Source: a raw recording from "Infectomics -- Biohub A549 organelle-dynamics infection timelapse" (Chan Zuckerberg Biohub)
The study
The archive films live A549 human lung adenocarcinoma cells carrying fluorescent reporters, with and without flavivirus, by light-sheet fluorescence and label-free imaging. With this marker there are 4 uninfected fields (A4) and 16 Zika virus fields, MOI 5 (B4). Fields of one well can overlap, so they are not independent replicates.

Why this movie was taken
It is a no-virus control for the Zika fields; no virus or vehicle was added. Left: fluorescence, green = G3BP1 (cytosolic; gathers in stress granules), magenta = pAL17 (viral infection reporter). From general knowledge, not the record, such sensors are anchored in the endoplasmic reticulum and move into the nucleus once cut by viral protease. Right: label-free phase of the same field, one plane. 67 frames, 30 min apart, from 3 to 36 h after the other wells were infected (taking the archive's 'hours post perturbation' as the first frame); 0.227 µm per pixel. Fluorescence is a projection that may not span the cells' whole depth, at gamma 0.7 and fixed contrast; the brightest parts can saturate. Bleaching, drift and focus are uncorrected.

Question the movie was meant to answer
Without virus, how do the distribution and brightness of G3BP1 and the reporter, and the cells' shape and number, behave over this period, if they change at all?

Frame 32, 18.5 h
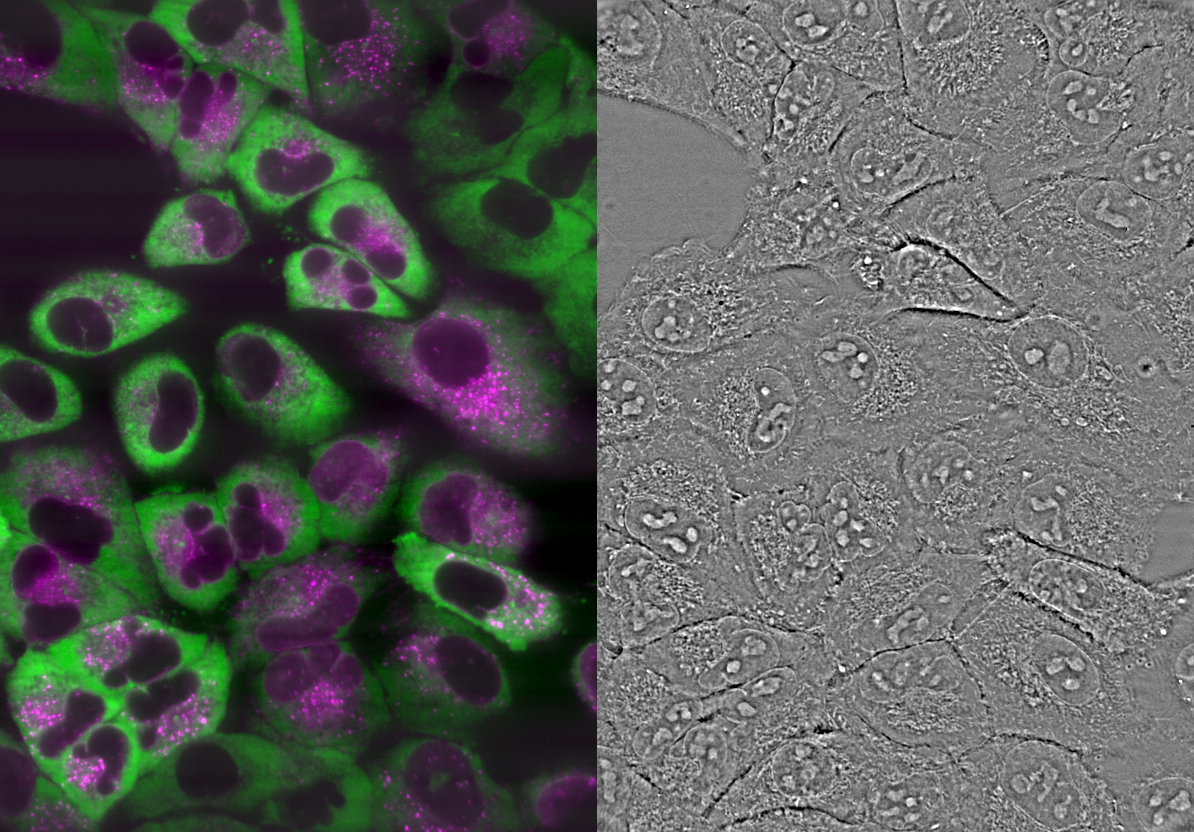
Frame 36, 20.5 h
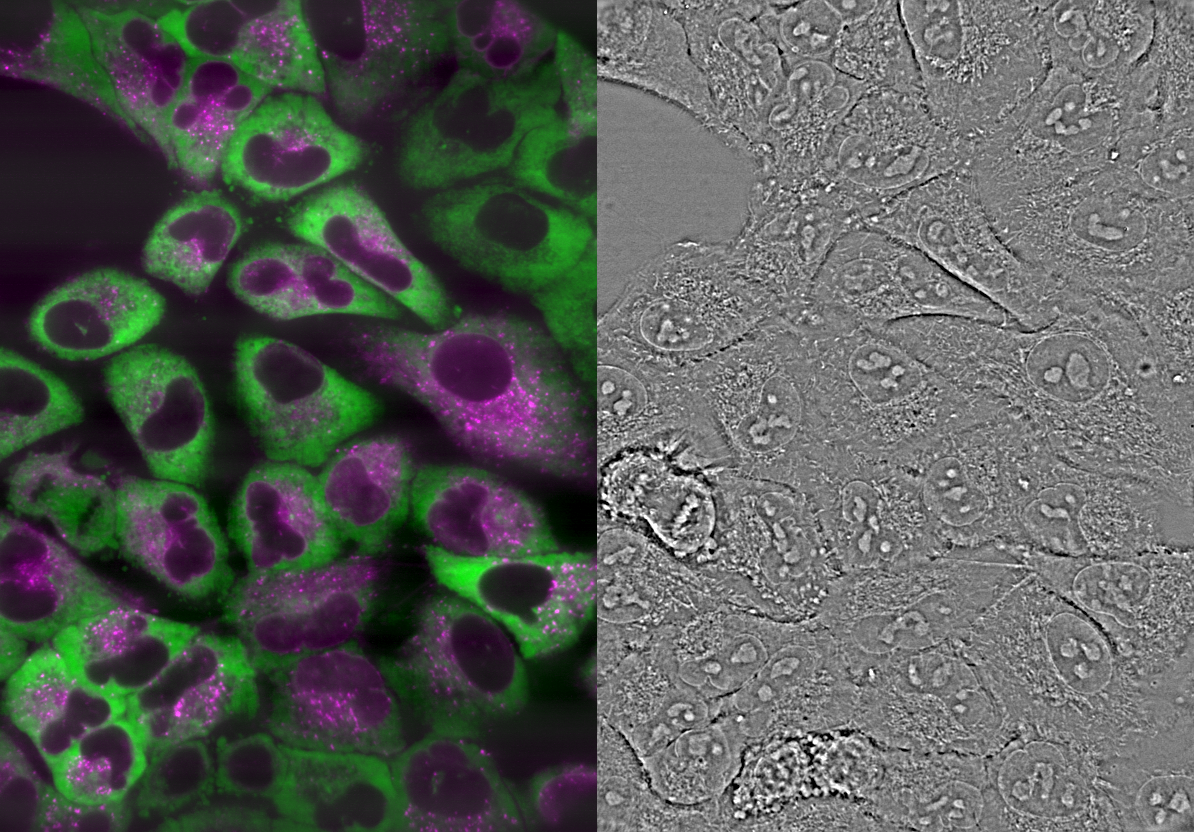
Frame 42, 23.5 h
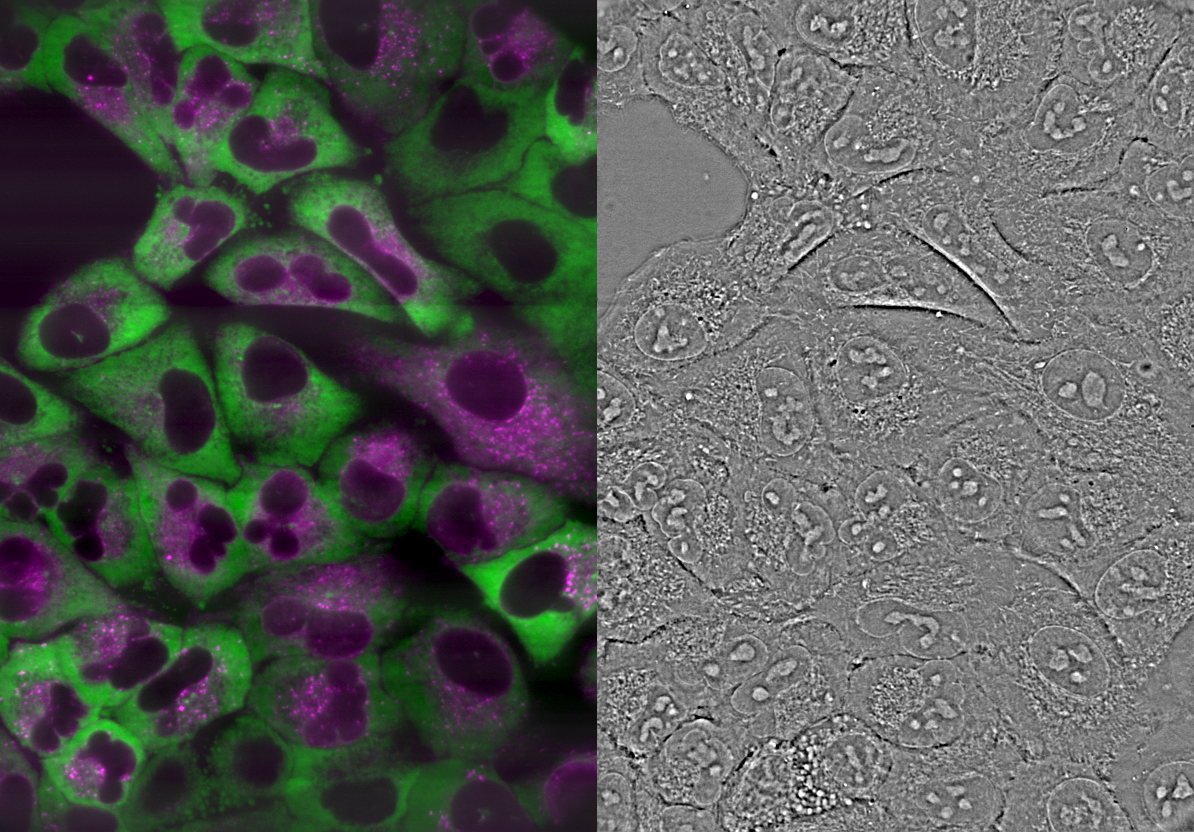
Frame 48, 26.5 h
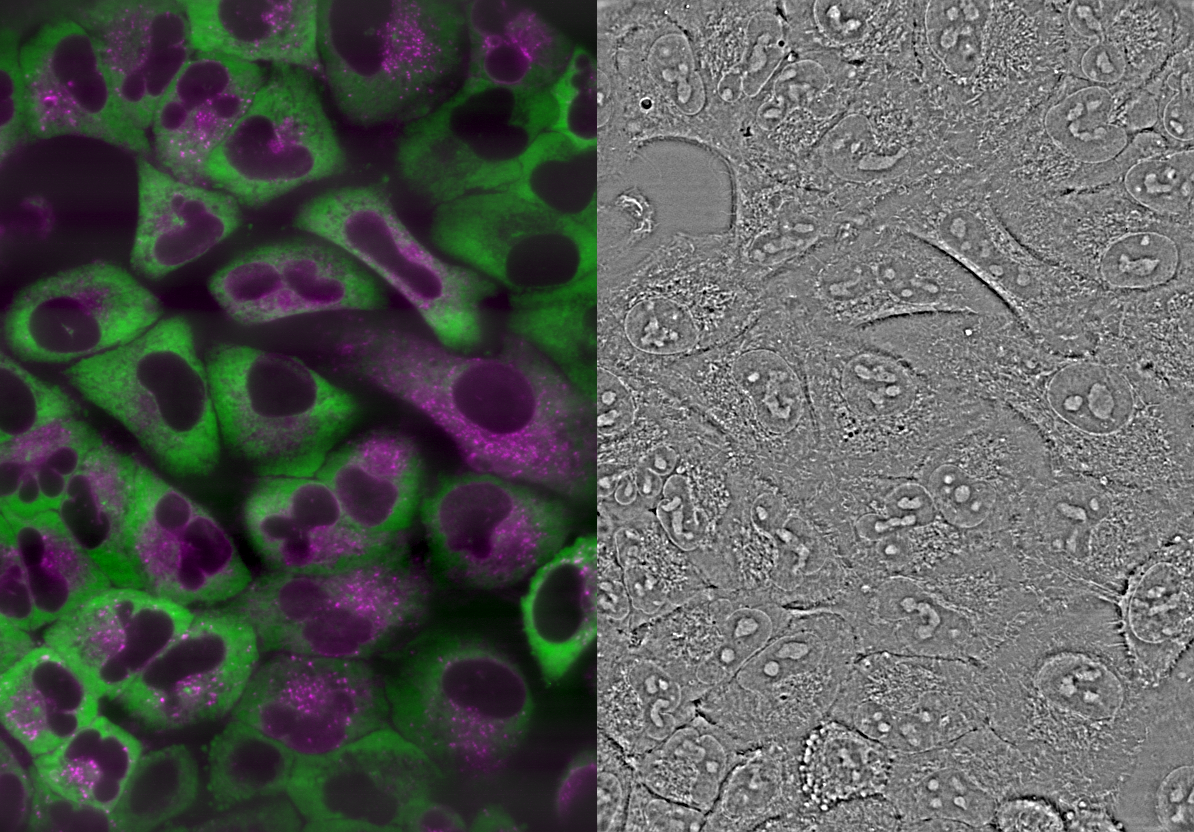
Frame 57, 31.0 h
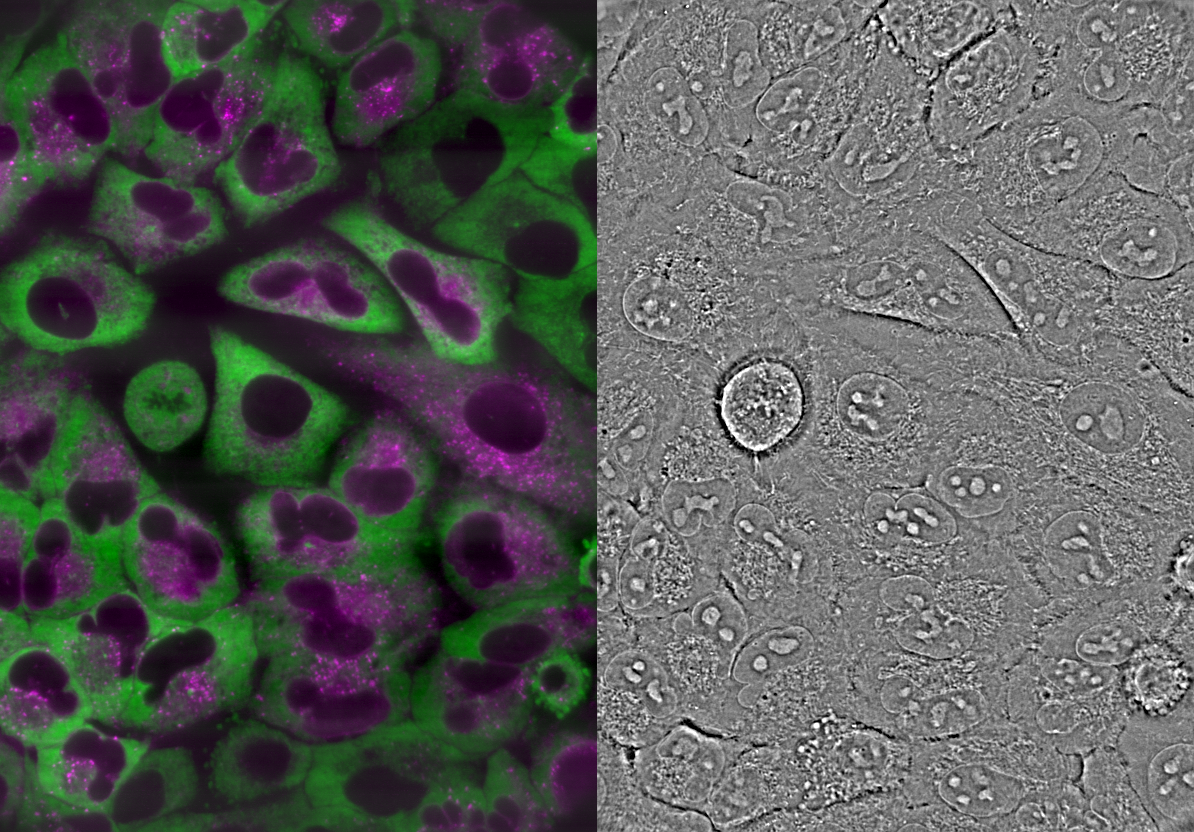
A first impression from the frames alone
Some nuclei may re-form as rings around trapped cytoplasm, and the hole may become the later cleft or lobe. At 32.0 h the lower daughter's new nucleus looks like a G3BP1-free ring with a paler centre containing G3BP1 and reporter; by 33-34 h that nucleus is notched or C-shaped. A compact ring was also noted at the upper edge at 16.5 h. Known: telophase chromosome masses are often toroidal around the spindle axis. Inference: incomplete closure of that hole, with centrosomal membranes in it, could produce clefts, C shapes and the long-lived nuclear streak by one route, without missegregation. Two clear views is a small sample, and a fold seen end-on would look the same.

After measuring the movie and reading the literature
Newborn nuclei form rings that rarely predict lobes
Nine of 80 newly divided cancer-cell daughters showed a nucleus re-forming as a ring around cytoplasm, but only four of those nine holes visibly became a bay, and rings did not go on to be lobed more often than other nuclei.

The test the idea most needs went against it. If a hole trapped in a re-forming nucleus produces later clefts, ring daughters should be lobed more often. Scored with shuffled labels in three uninfected fields, 4 of 9 rings were lobed two hours later, against 27 of 41 other formed nuclei (p = 0.27); rings plus bays were no more lobed than solid nuclei (21/34 vs 10/16, p = 1.0). With 9 rings a weak link is not excluded. One scorer had already seen the strips, sisters are linked, and 30 min sampling misses short-lived rings.

The rings themselves are there: 9 of 80 daughters, from 7 divisions. In the named daughter at 32.0 h the G3BP1-free nucleus surrounds a centre carrying G3BP1 and reporter, at 0.73 of cytoplasm contrast with a darker wall in all 24 directions, shrinking to 0.35 and 0.21 over the next hour before opening as a notch. The 16.5 h ring is visible but near the image border.

Following all nine rings, the hole visibly continues as a pocket or bay in four and has gone by the next frame in five. The clearest, field 001001 frame 31, becomes a deep bay facing the reporter-rich region at frame 32 and then a lobed nucleus. Conversely, the solid right daughter at main frame 62 is C-shaped one frame later.

The long-lived streak has one worked example. A bay at frames 6-8 closes to an internal streak that is visible from frame 9 to 62-63, and disappears when the cell divides at 64. This shows a streak arising from a post-mitotic bay in 1 cell; no ring was seen in it. None of the 26 bay-scored daughters showed a comparable streak 4 h further on, although several had moved out of view.

Could processing have made this? Not noise or saturation. But the fluorescence is a projection, so cytoplasm above or below a dent would look like a hole, and a surface groove like a streak; the 30 min interval hides the transition. Cause is untested: no DNA, lamin or centrosome marker, so missegregation is not excluded. The claim reaches only uninfected reporter cells from one well.

The record has no paper. Doughnut telophases and nuclei around centrosomal microtubules and Golgi are known with excess TPX2 (PMC7072206). What remains is a modest live example in cells given no drug or virus: transient rings, mostly resolved, and a single bay-to-streak history.

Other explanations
1. The closed hole is a pole-side cup seen end-on or cytoplasm above a dent. For: bays (26) outnumber rings (9), and one ring opens as a bay in the next frame (001001 frames 31-32). Against: nothing decisive. About 50%; compatible with the best explanation.
2. Lobes come from other routes (multi-part reassembly, interphase forces). For: solid and plate-stage daughters lobe 22/32; several nuclei gain separate round lobes over 1-2 h (M7, M8). Against: 4 hole-to-bay continuities. About 65% for most lobes.
3. Missegregation making toroidal or lobed nuclei. No DNA marker, so untested. About 20% contributing.
4. Focus, noise or display artefact. Against: both channels, three consecutive frames in the named cell, no saturation, walls in all directions. Below 5%.
5. Reporter or light stress at mitotic exit. No unlabelled control; cannot be excluded.

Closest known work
Nearest: PMC7072206 (opened, passages read). RPE-1 cells overexpressing TPX2 show doughnut chromatin from telophase around astral microtubules and doughnut interphase nuclei, often with centrosomes inside, lamin B1 lining the hole, Golgi and stable microtubules as obstacles. Same: ring at telophase around presumed pole material. Differs: overexpression; there doughnuts persist into interphase, here most holes vanish and no TPX2 was manipulated. Left as new: only the live time course in cells with no drug or virus, including one bay that became a streak lasting to the next mitosis.
PMC12669695 (opened, passages): Aurora A loss makes chromosomes bend around NuMA-rich poles and alters nuclear shape; perturbed, bending rather than closed ring.
PMC10822581 (opened, passages): toroidal nuclei with cytosol in the void as a chromosomal-instability marker, in 80% of screened lines; no formation film.
PMC4350100 (opened, passages): YB-1 loss gives lobulated nuclei via telophase reassembly.
PMC13327547 (opened, passages): progerin lobulation needs mitosis.
PMC10668030, PMC6286407 (abstracts only): hole closure around spindle microtubules.

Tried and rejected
Automatic hole-prominence and solidity scores: peaks fell on cell borders and masks leaked into neighbours, so not used. Interphase control in a check was mis-centred on cytoplasm (83% of rays darker), so the ray test has only one valid solid control (50%; another, the frame-62 left daughter, gave 58%). Streak height in a check is contaminated by tracking drift late on, so only its presence in the pictures is used. Phase-halo detection found mostly debris and served only to list candidates; some divisions are certainly missed. Two doughnut-nucleus searches gave little. Zika field not scored.

